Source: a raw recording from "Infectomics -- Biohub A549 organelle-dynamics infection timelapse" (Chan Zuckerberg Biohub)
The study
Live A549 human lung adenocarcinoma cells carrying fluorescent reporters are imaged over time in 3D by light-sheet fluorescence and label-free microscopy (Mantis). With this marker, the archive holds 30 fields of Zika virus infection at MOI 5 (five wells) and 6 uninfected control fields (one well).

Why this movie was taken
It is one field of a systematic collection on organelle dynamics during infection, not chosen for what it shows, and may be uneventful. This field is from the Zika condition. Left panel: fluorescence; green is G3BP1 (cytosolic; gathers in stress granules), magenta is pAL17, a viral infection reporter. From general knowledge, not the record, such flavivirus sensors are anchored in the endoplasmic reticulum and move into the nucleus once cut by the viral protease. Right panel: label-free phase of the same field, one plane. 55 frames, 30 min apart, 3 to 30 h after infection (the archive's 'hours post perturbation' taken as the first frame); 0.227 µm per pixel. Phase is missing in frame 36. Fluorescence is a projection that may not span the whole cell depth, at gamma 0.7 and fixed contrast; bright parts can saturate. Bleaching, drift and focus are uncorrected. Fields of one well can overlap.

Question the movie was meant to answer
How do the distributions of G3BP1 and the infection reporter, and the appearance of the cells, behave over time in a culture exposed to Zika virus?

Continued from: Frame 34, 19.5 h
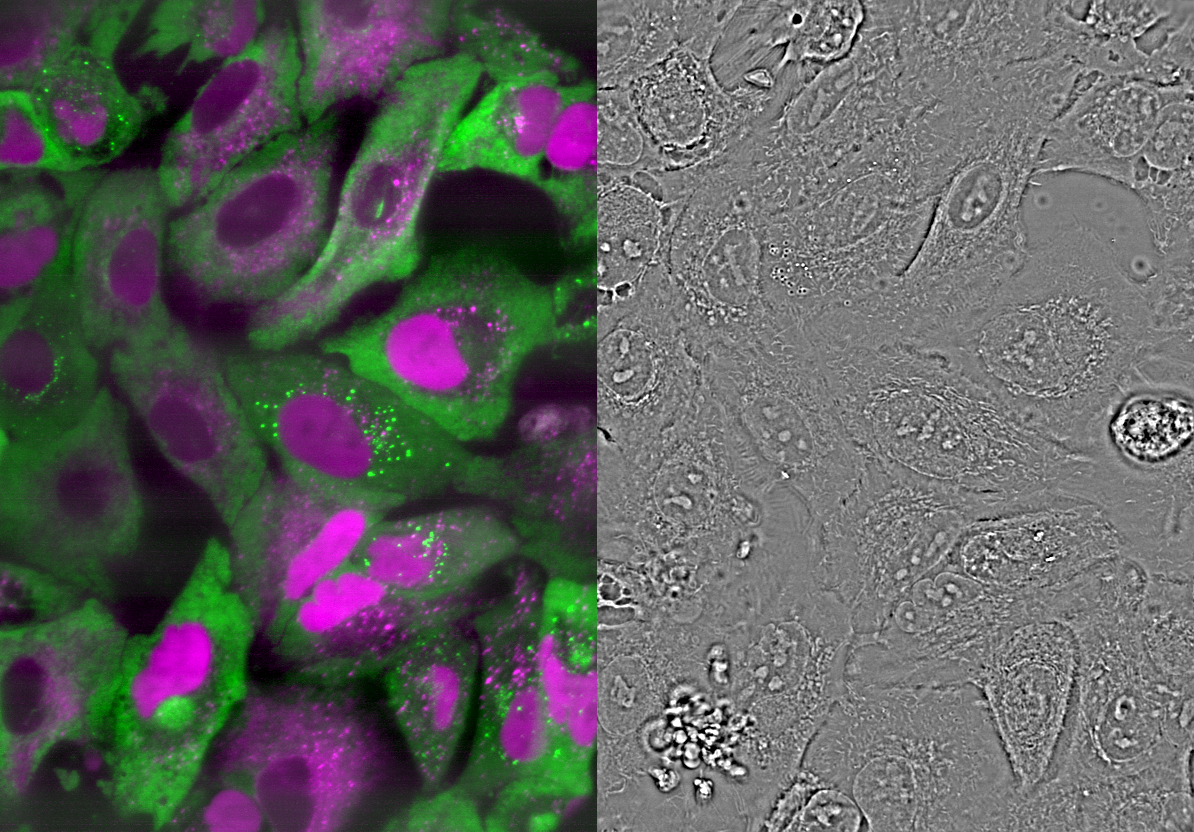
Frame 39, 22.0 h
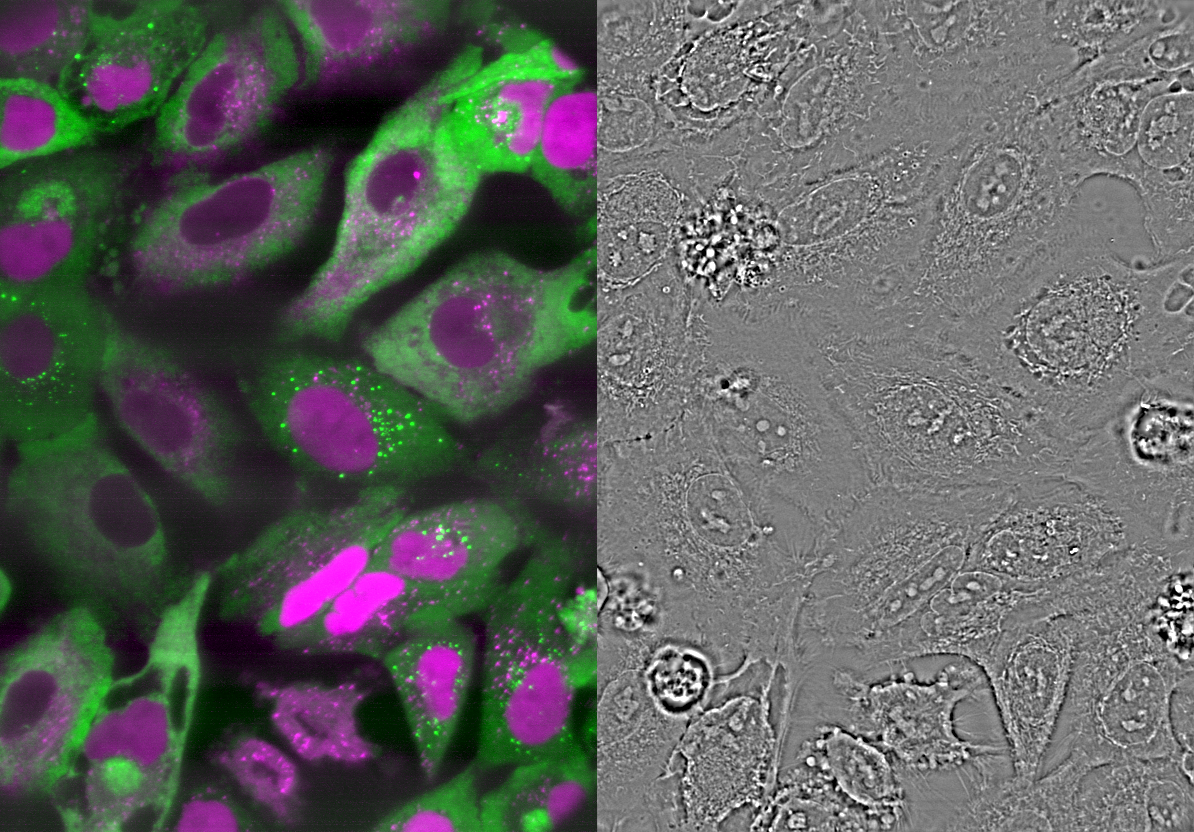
Two long-infected-looking cells now lose their nuclear confinement of cleaved reporter. In both the tapered cell and the strongly G3BP1-positive cell, nuclear pAL17 drops sharply between 21.5 and 22 h, to about a third in the tapered cell, while pAL17 rises throughout the cytoplasm, so the reporter has probably leaked out rather than been degraded. Both nuclei still exclude G3BP1, so the barrier is not wholly gone. Mitotic entry, as the envelope and pores begin to open, is one explanation; damage to the envelope or pores early in cell death is another, and neither cell has rounded or blebbed. The strongly positive cell first filled with large vacuoles from about 21 h, whereas the tapered one did not, so vacuolation is not required.

Two other cells bleb by 21 h: the vacuolated right-edge cell, and the dim-nucleus cell left of the upper cluster. The latter had granules at 17.5 h and shows fine G3BP1 puncta again at 20.5 h, one frame before it blebs. Strong nuclear pAL17 is therefore not required for death, but G3BP1 condensation preceded it here too. Below the cluster, a cell with a dim nucleus rounds at 21.5 h and is two bodies at 22 h, consistent with division. The broad central cell keeps its granules, and the small triangular cell at lower right shows clearer granules as its nuclear pAL17 brightens.

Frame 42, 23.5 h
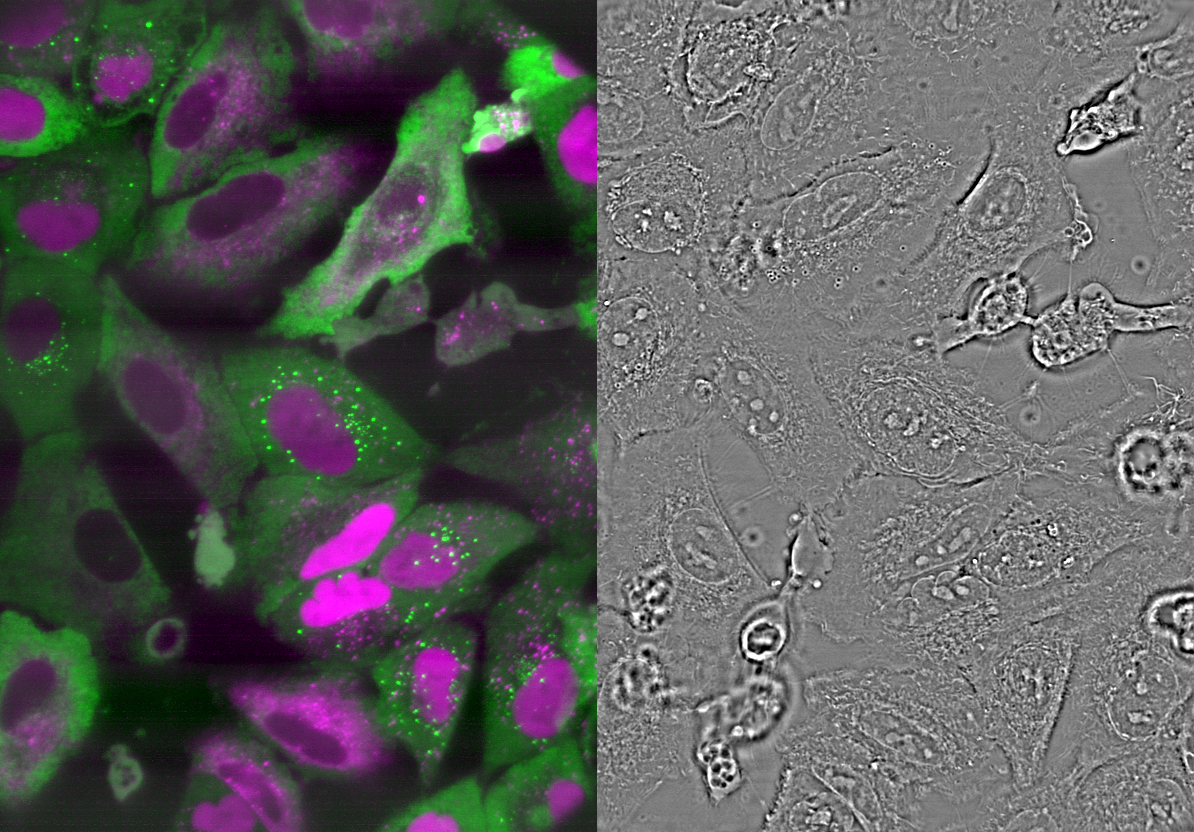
The two cells that lost nuclear pAL17 at 22 h both now round up, and their forms fit mitosis better than death. The tapered cell, beneath the elongated G3BP1-rich cell, contracts onto retraction fibres at 22.5 h with its nuclear outline gone, and is two joined bodies at 23.5 h. Division is likely, though their uneven shapes leave fragmentation possible. The strongly G3BP1-positive cell contracts to a teardrop at 22.5 h, pAL17 dispersed through it and vacuoles intact, and is several separate bodies at 23.5 h, so division or fragmentation remains open there. Loss of nuclear reporter thus preceded rounding by about 30 min, as expected when the nuclear envelope opens for mitosis. The earlier pair below the cluster respreads with dark nuclei, confirming division.

Infected-looking cells also keep dying. The upper-right cell, with nuclear pAL17 and a G3BP1-rich perinuclear mass, blebs by 22.5 h and shrinks to a remnant, consistent with apoptosis.

Stress granules persist in the broad central cell and spread outward in the oval cell. In a left-edge cell a ring-like G3BP1 mass breaks up by 23 h, leaving scattered puncta, so such assemblies can dissolve or convert to granules. The lower bright central nucleus becomes more lobed, perhaps deformed by neighbouring organelles.

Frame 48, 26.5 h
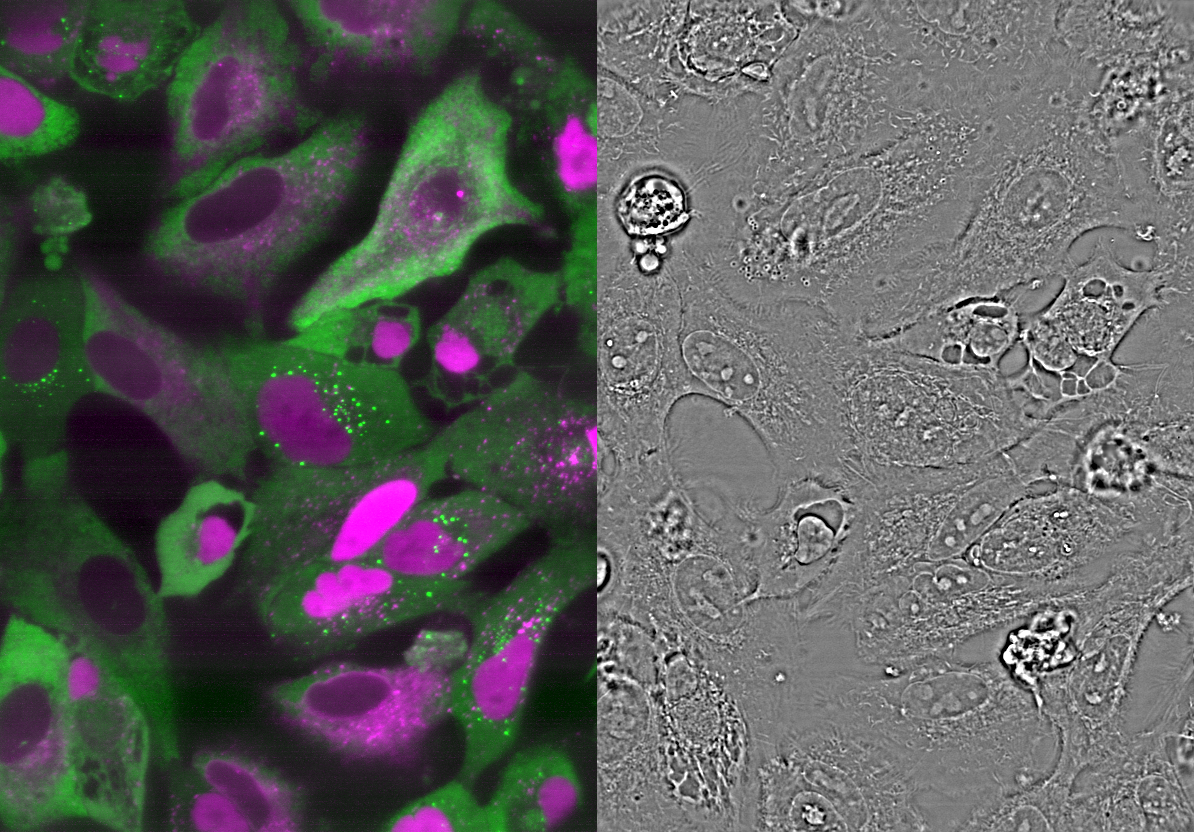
Infected-looking A549 cells can still divide. The strongly G3BP1-positive cell has divided rather than fragmented: by 24 h two bodies respread, and nuclear pAL17 reappears in both over the next hour or two. At least one large vacuole persists in the upper daughter, beside its nucleus. The tapered cell's joined pair beneath the elongated G3BP1-rich cell also respreads as daughters. Their compact nuclei fill with pAL17 from 24.5 h, probably re-imported cleaved reporter, while vacuole-like, G3BP1-free compartments multiply around them. In both lineages the loss of nuclear reporter at 22 h was therefore probably mitotic envelope opening, not lethal damage.

Death continues abruptly elsewhere. The small triangular cell at lower right keeps distinct stress granules at 24 h but blebs by 24.5 h. So does the left-edge cell with nuclear pAL17 whose ring-like G3BP1 mass had broken into puncta by 23 h, so losing that mass did not signal recovery. Both deaths are consistent with apoptosis. Granules persist in the broad central cell, which shows that they can be carried for many hours without death. The elongated G3BP1-rich cell stays spread with a dim nucleus and smooth G3BP1, looking uninfected or at an early stage.

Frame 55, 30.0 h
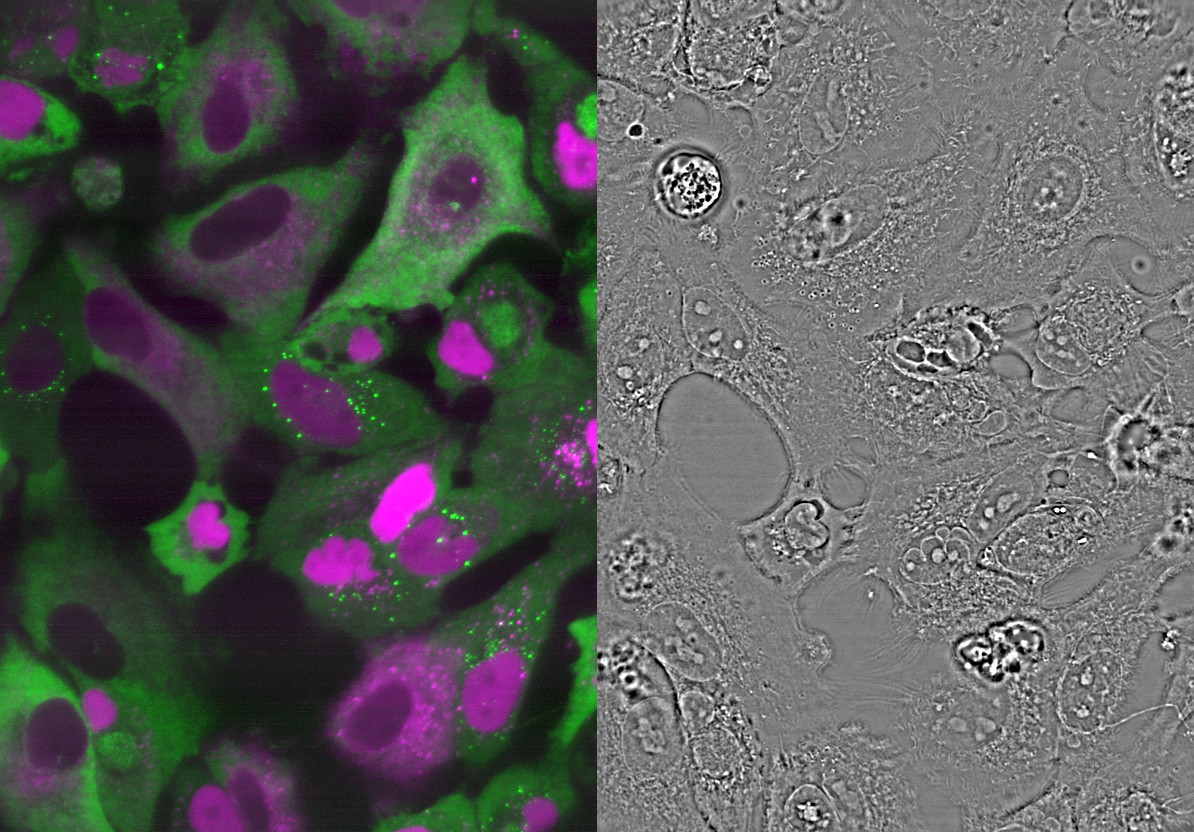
By the last frame the A549 cells mostly remodel rather than die: no new blebbing is evident, so infection-associated stress can be sustained or partly reversed. In the right-hand daughter beneath the elongated G3BP1-rich cell, vacuoles shrink from about 27.5 h and are largely gone by 28.5 h. The lower-left daughter also loses most of its vacuoles. Both end with a rounded G3BP1-rich mass beside the nucleus, perhaps reorganised ER or condensed G3BP1. In the lower-left lineage the mother carried such a mass before mitosis, so the structure can rebuild after division. The left-hand sister keeps its vacuoles, while the small cell beside the gap loses much of the large vacuole capping its nucleus, which becomes notched. Vacuoles have probably drained or fused with other membranes.

Stress granules persist in the broad central and oval cells, consistent with prolonged translational stress or slow clearance. A spread right-edge cell with a bright nucleus gains G3BP1 puncta from about 28 h, so new condensation still begins this late. The elongated cell keeps a dim nucleus that excludes G3BP1, as it has from the start. Many nuclei remain pAL17-dim, so apparent protease activity is still uneven at 30 h.

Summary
Zika translates and replicates on ER membranes. Its protease should release pAL17 into the nucleus, while stalled translation can condense G3BP1 into stress granules. At 3 h G3BP1 was smooth and pAL17 mostly perinuclear. Nuclear pAL17 rose cell by cell from about 5–6 h, clearly by 9.5 h. Stress granules appeared from 11 h, at first in cells with bright nuclei, later also in dim ones. In some cells they came and went within about an hour; in the broad central cell they lasted from 13 to 30 h. G3BP1-rich masses in nuclear notches appeared from about 12 h and large vacuoles from about 16 h. Cells blebbed and shrank, as in apoptosis, between about 14 and 24.5 h, while others divided, including infected-looking ones.

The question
Largely answered. pAL17 shifts from perinuclear puncta to nuclei in a growing but uneven subset (3, 10.5 and 16.5 h). G3BP1 stays diffuse in many cells but forms scattered granules or larger masses in others (16.5, 22 and 30 h). The two responses are loosely coupled: the tapered cell had a bright nucleus without granules, while a left-edge cell kept granules with a dim nucleus. Phase adds vacuolation, blebbing deaths and divisions. In two uninfected fields of one well (overlapping, so not independent), nuclei stayed dim, G3BP1 smooth and cells kept dividing, with blebbing rare; infected fields from two other wells showed nuclear reporter and granules. That ties the changes to infection, but no viral stain or protease-dead reporter proves cleavage in a given cell, and thickness and focus affect apparent intensity.

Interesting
1. Granules behave in two ways. The cell beside the broad central one held them in a single frame, at 15 h; the upper-right cell lost most of its own within 30 min; the broad cell kept about 30 for many hours. Sporadically oscillating granules are known for dengue, and in Huh7 cells Zika foci formed without PKR [PMC5225315], although other work implicates PKR and the unfolded protein response [cited in PMC6613768]. Confident of the pulses, unsure of the trigger. Test: imaging every few minutes with a translation reporter, in PKR-knockout cells and with ISRIB.

2. Nuclear pAL17 disperses about 30 min before rounding in the tapered and strongly G3BP1-positive cells, then returns in daughters. Mitotic envelope opening explains this better than lethal damage. Fairly confident. Test: faster imaging with chromatin and lamin markers.

3. Vacuoles can survive division and later shrink, and in two cells their loss at 17–19.5 h coincided with new granules. Some daughters end with rounded perinuclear G3BP1 masses. Elsewhere Zika vacuoles are ER-derived [PMC6971992]; the masses may be replication compartments or aggregates. Confident of the shrinkage, unsure of identity. Test: ER and endosome markers, NS3 and double-stranded RNA staining, correlative electron microscopy.

The slow dimming of granule-bearing nuclei after 16.5 h (about 30–40%) needs no biological cause: a dim upper-cluster nucleus fades equally, as bleaching would do.

